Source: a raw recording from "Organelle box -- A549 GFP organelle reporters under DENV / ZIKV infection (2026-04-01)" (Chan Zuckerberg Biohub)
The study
Live A549 human lung adenocarcinoma cells, each well carrying one GFP-tagged organelle marker (SEC61B, TOMM20, EEA1 or CLTA), were filmed uninfected or after adding Dengue or Zika virus, two wells per condition for this marker. Filming began a few hours after virus was added to the infected wells; the dose is not given.

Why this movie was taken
It is one field of uninfected control well D2, one of 17 uninfected CLTA fields, for comparison with the infected wells. It was not chosen for any event and may be uneventful. Left: GFP-tagged CLTA, a marker for clathrin-coated vesicles, as a maximum projection that may not span the cells' whole depth (gamma 0.7, fixed contrast, reduced size; the brightest parts can saturate). Right: label-free phase of the same field, one plane. Spinning-disk confocal, 0.352 µm per pixel. Only 4 frames, at 0, 6, 12 and 18 h after the first, so cells can move, divide or detach unseen between frames, and single vesicles cannot be followed. No correction for bleaching, drift or focus was added. There is no nuclear or infection channel.

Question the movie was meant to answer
Without virus, how do the distribution and brightness of the CLTA signal, and the cells' number, shape and coverage, compare across 18 h, and what, if anything, changes?

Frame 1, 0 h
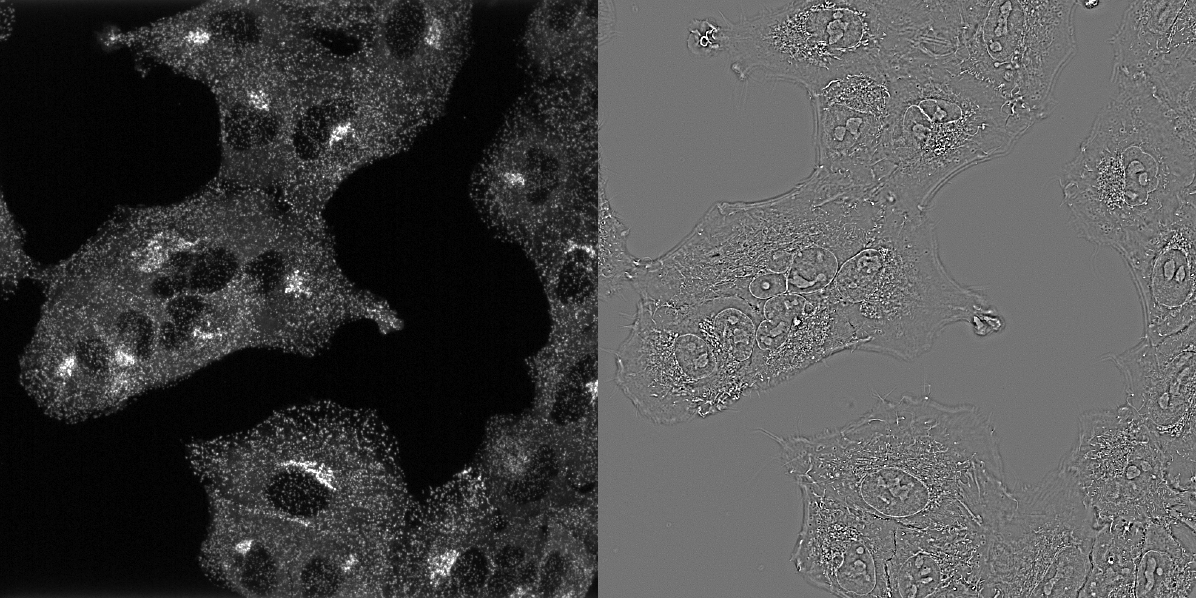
These A549 cells are running clathrin traffic at two main sites. Clathrin light chain A binds the heavy chain in three-legged triskelia, which assemble into coats that bud cargo vesicles from the plasma membrane, the trans-Golgi network and endosomes, then disassemble back into a cytosolic pool. Here, GFP-tagged CLTA marks fine puncta across every cell, probably mostly surface pits and vesicles; those lying over the dark nuclei fit coats on the membrane above or below, merged by the projection. The brighter clusters beside the nuclei are most likely trans-Golgi and nearby endosomal coats; in one large cell below the central island, they form a ribbon curving along the nucleus. The dim haze between puncta fits unassembled clathrin, which nuclei exclude.

The cells are flat, well spread and joined in islands with broad bare gaps, so they have room to migrate and divide; no rounded mitotic cell is evident. Several nuclei of unequal size crowd the central island, where unclear borders leave open whether some cells are multinucleate. Slender protrusions end in knobs, possibly retracting tails.

In other work, dengue and Zika commonly enter through clathrin-mediated endocytosis. This uninfected field asks how much clathrin organization and cell coverage change over 18 h without virus.

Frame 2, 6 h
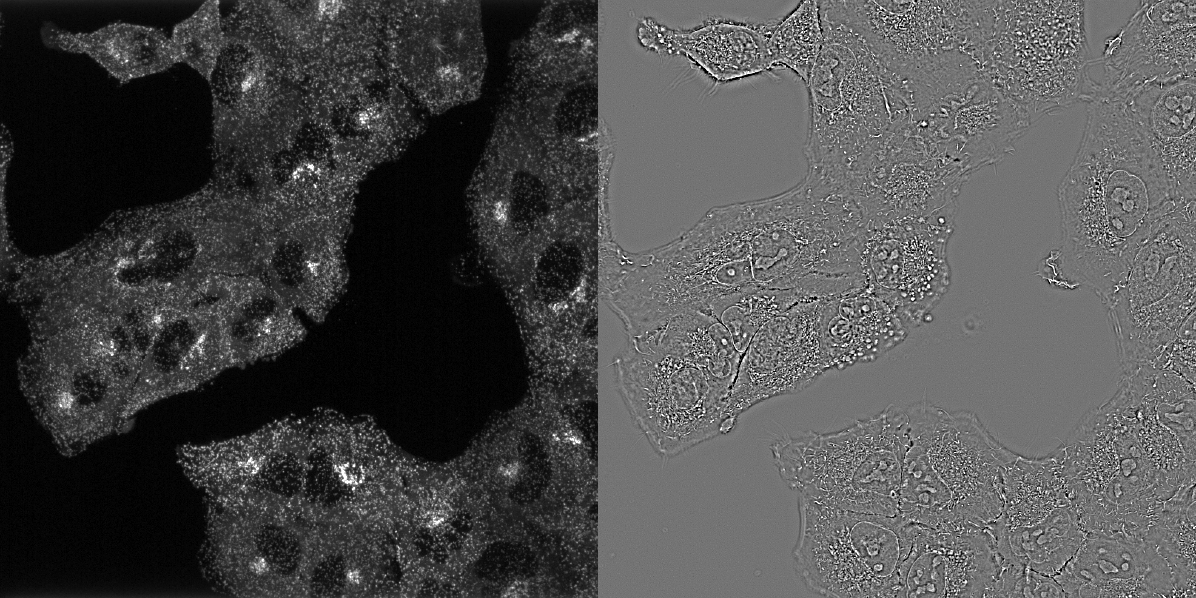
One A549 cell at the upper island's edge has most likely entered mitosis. Two small star-shaped CLTA foci with radiating lines lie about 9 µm apart in it, its nuclear shadow has gone, and its puncta are less than half as dense as in a neighbour. Clathrin light chain A joins the mitotic spindle in other human cells (PMC7875487), so the foci are probably the poles of a forming spindle. The cell is still flat and keeps a compact CLTA cluster, as expected if the Golgi has not yet dispersed, so early mitosis (prometaphase) fits best.

The large cell below the central island most likely divided: where one big nucleus carried a ribbon of CLTA, two smaller nuclei now sit side by side in separate cells, each with its own cluster on the side away from its neighbour. In other mammalian cells the Golgi breaks up in mitosis and reforms in each daughter, which would explain one ribbon becoming two clusters.

The central island has withdrawn its knobbed protrusion, and two cells with bubbly margins meet there at a notch, perhaps recently divided. Clearer borders separate several crowded nuclei, though one cell may still hold more than one. At the upper island two narrow, thick-edged cells joined at a waist reach farther into the gap, perhaps stretched or also newly divided. Spreading has filled the inlet between the islands. The other cells keep dense puncta and clusters beside their nuclei, without clear overall brightening or loss.

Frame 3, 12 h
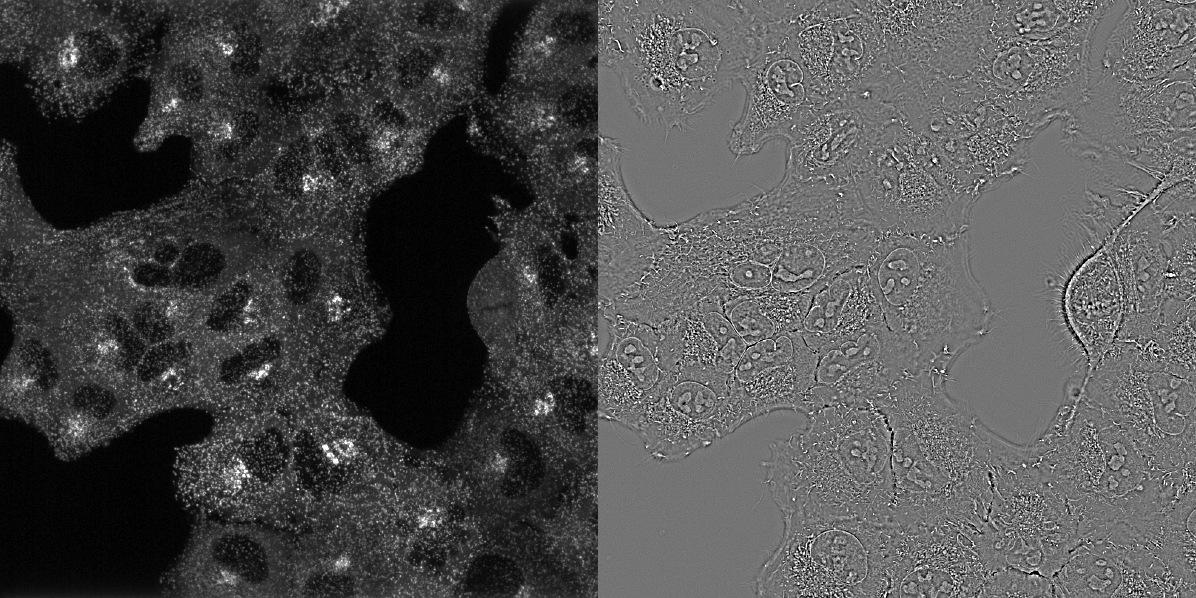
One cell at the edge of the right-hand island is now most likely in metaphase. It has drawn in to a thick-edged spindle shape fringed by fine filaments, probably retraction fibres. It shows no dark nucleus or bright CLTA cluster, and a thin dark bar about 9 µm long crosses diffuse signal at right angles to the cell's length, as expected if aligned chromosomes exclude clathrin while the Golgi is dispersed. Distinct puncta are about half as dense as in a neighbour. In other mitotic cells coated pits persist at the surface but stall (PMC3924242), so rounding out of the projected depth may explain this as well as coat loss. No clear spindle shows here.

The cell with two CLTA foci at 6 h has most likely completed its division: two interphase nuclei now lie there on either side of a border, each with its own CLTA cluster and no foci, so spindle clathrin has probably returned to membrane traffic.

The interphase cells keep dense puncta and clusters beside the nuclei. Spreading has joined the central and lower islands, and the two bubbly-margined cells have flattened, closing their notch, consistent with recovery after division. More nuclei occupy the central island, so division as well as migration probably fills the gaps. One cell there still holds a large nucleus and smaller ones with no border between them, strengthening the case for multinucleation.

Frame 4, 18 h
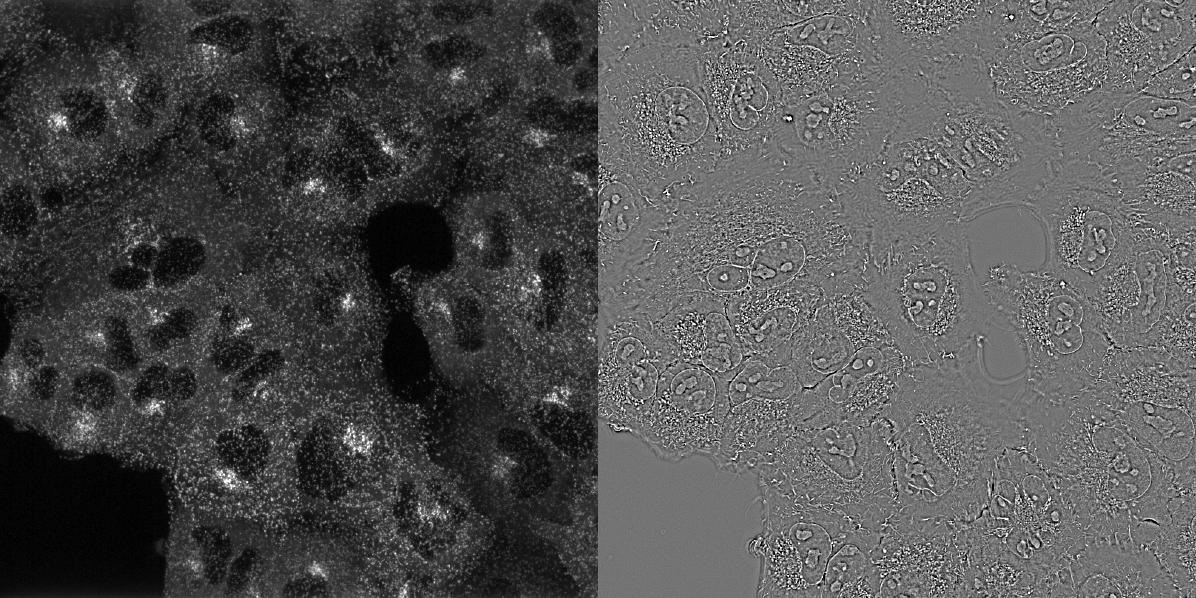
The A549 cells have nearly closed their monolayer, and the metaphase cell has most likely divided. Two compact cells now sit one beyond the other along the right-hand island's edge where it stood, their nuclei about 30 µm apart, each with its own CLTA cluster, as expected if the Golgi reassembled and clathrin coats returned there. The lower probable daughter has spread across the gap to touch the central island, leaving two holes of about 660 and 400 µm². One larger bare area remains below the central island.

Cells from both sides have closed the upper-left gap. CLTA is sparse and dim along part of the new meeting zone, probably because the spreading margins are thin. The large nucleus and its two small companions have stayed together without a border, sharing one loose cluster that reaches between them, which makes multinucleation likely.

Across 18 h without virus, bare ground falls from about 40% of the field to about 9%, and nuclei become more numerous through probable division and migration, with no clear cell loss. The density of puncta and the typical signal of the cell bodies hold steady, but the bright clusters weaken gradually, to about half their initial signal per covered area. Uniform bleaching alone would dim the haze too; smaller or looser Golgi clusters after division and spreading may contribute, and so may focus. Clathrin organization otherwise varies mainly with mitosis and spreading.

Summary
A549 cells use clathrin coats to bud cargo from the plasma membrane, trans-Golgi network and endosomes. GFP-tagged CLTA marks this traffic as puncta across each cell and, most likely, as trans-Golgi and endosomal coats in clusters beside the nuclei. At 0 h, flat cells formed islands separated by wide bare gaps. By 6 h, a large cell with a CLTA ribbon had most likely divided into two cells, each with its own cluster; another cell, in probable early mitosis, carried CLTA on two star-shaped foci, probably spindle poles, and two neighbours in the central island had bubbly margins. By 12 h, two nuclei with clusters stood where the foci had been, the bubbly margins had flattened, the central and lower islands had joined, and one edge cell was probably in metaphase, with diffuse CLTA crossed by a dark bar. By 18 h, two interphase cells with clusters stood in its place, and spreading, migration and probable division had nearly closed the monolayer. Throughout, interphase cells kept both clathrin sites. Mitosis apparently thinned the puncta and moved some clathrin to the spindle; the cluster was still present in the early mitotic cell and absent in the metaphase cell. No division was seen from start to finish.

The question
The movie answers partly. Cell coverage changes clearly: bare ground falls from about 40% of the field at 0 h to about 9% at 18 h, nuclei become more numerous, and cells lose most of their free edges and knobbed protrusions. No cell loss is evident, though the gaps between frames could hide some. CLTA distribution keeps the same two-site pattern in interphase cells in all four frames, with the 6 h and 12 h mitotic cells as the exceptions. Brightness depends on the structure. Puncta density (about 0.16 per µm²) and the median signal of the covered area barely change, but signal in the bright clusters, per covered area, falls by about half. Three other uninfected fields, from this well and a second one, show a fall of about a quarter to a half, so infected wells should be compared against that decline. Uniform bleaching alone would not spare the median; smaller or looser clusters, cell thickness and focus could contribute. Saturation at 0 h would make the fall look smaller.

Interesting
1. One central-island cell holds a large nucleus and two small ones at 12 and 18 h, with similar nuclei there at 0 h. Failed cytokinesis or chromosome missegregation could produce this. Multinucleation is likely; its cause is unknown. Membrane and DNA labels with frequent imaging would test it.

2. The two probable mitotic cells differ. At 6 h, CLTA sits on two foci about 9 µm apart while the cell stays flat and keeps its cluster; at 12 h, the metaphase cell has no cluster and no clear spindle signal. Both have few distinct puncta. Coats may have partly disassembled, or depth may hide them from the projection, since surface pits persist in other mitotic cells (PMC3924242). Mitosis is likely in both; coat loss is uncertain. Full-depth stacks with DNA and tubulin dyes, an AP2 marker and transferrin uptake could separate spindle recruitment, coat loss and depth.

3. One probable daughter of the ribbon-bearing cell has a ring-like CLTA cluster at 6 h, coarse round spots at about the same place at 12 h and a finer cluster at 18 h. Its Golgi or endosomes may remodel after division. Confidence is low, because cell identity is inferred. Trans-Golgi and endosome markers imaged every few minutes would identify the structures.

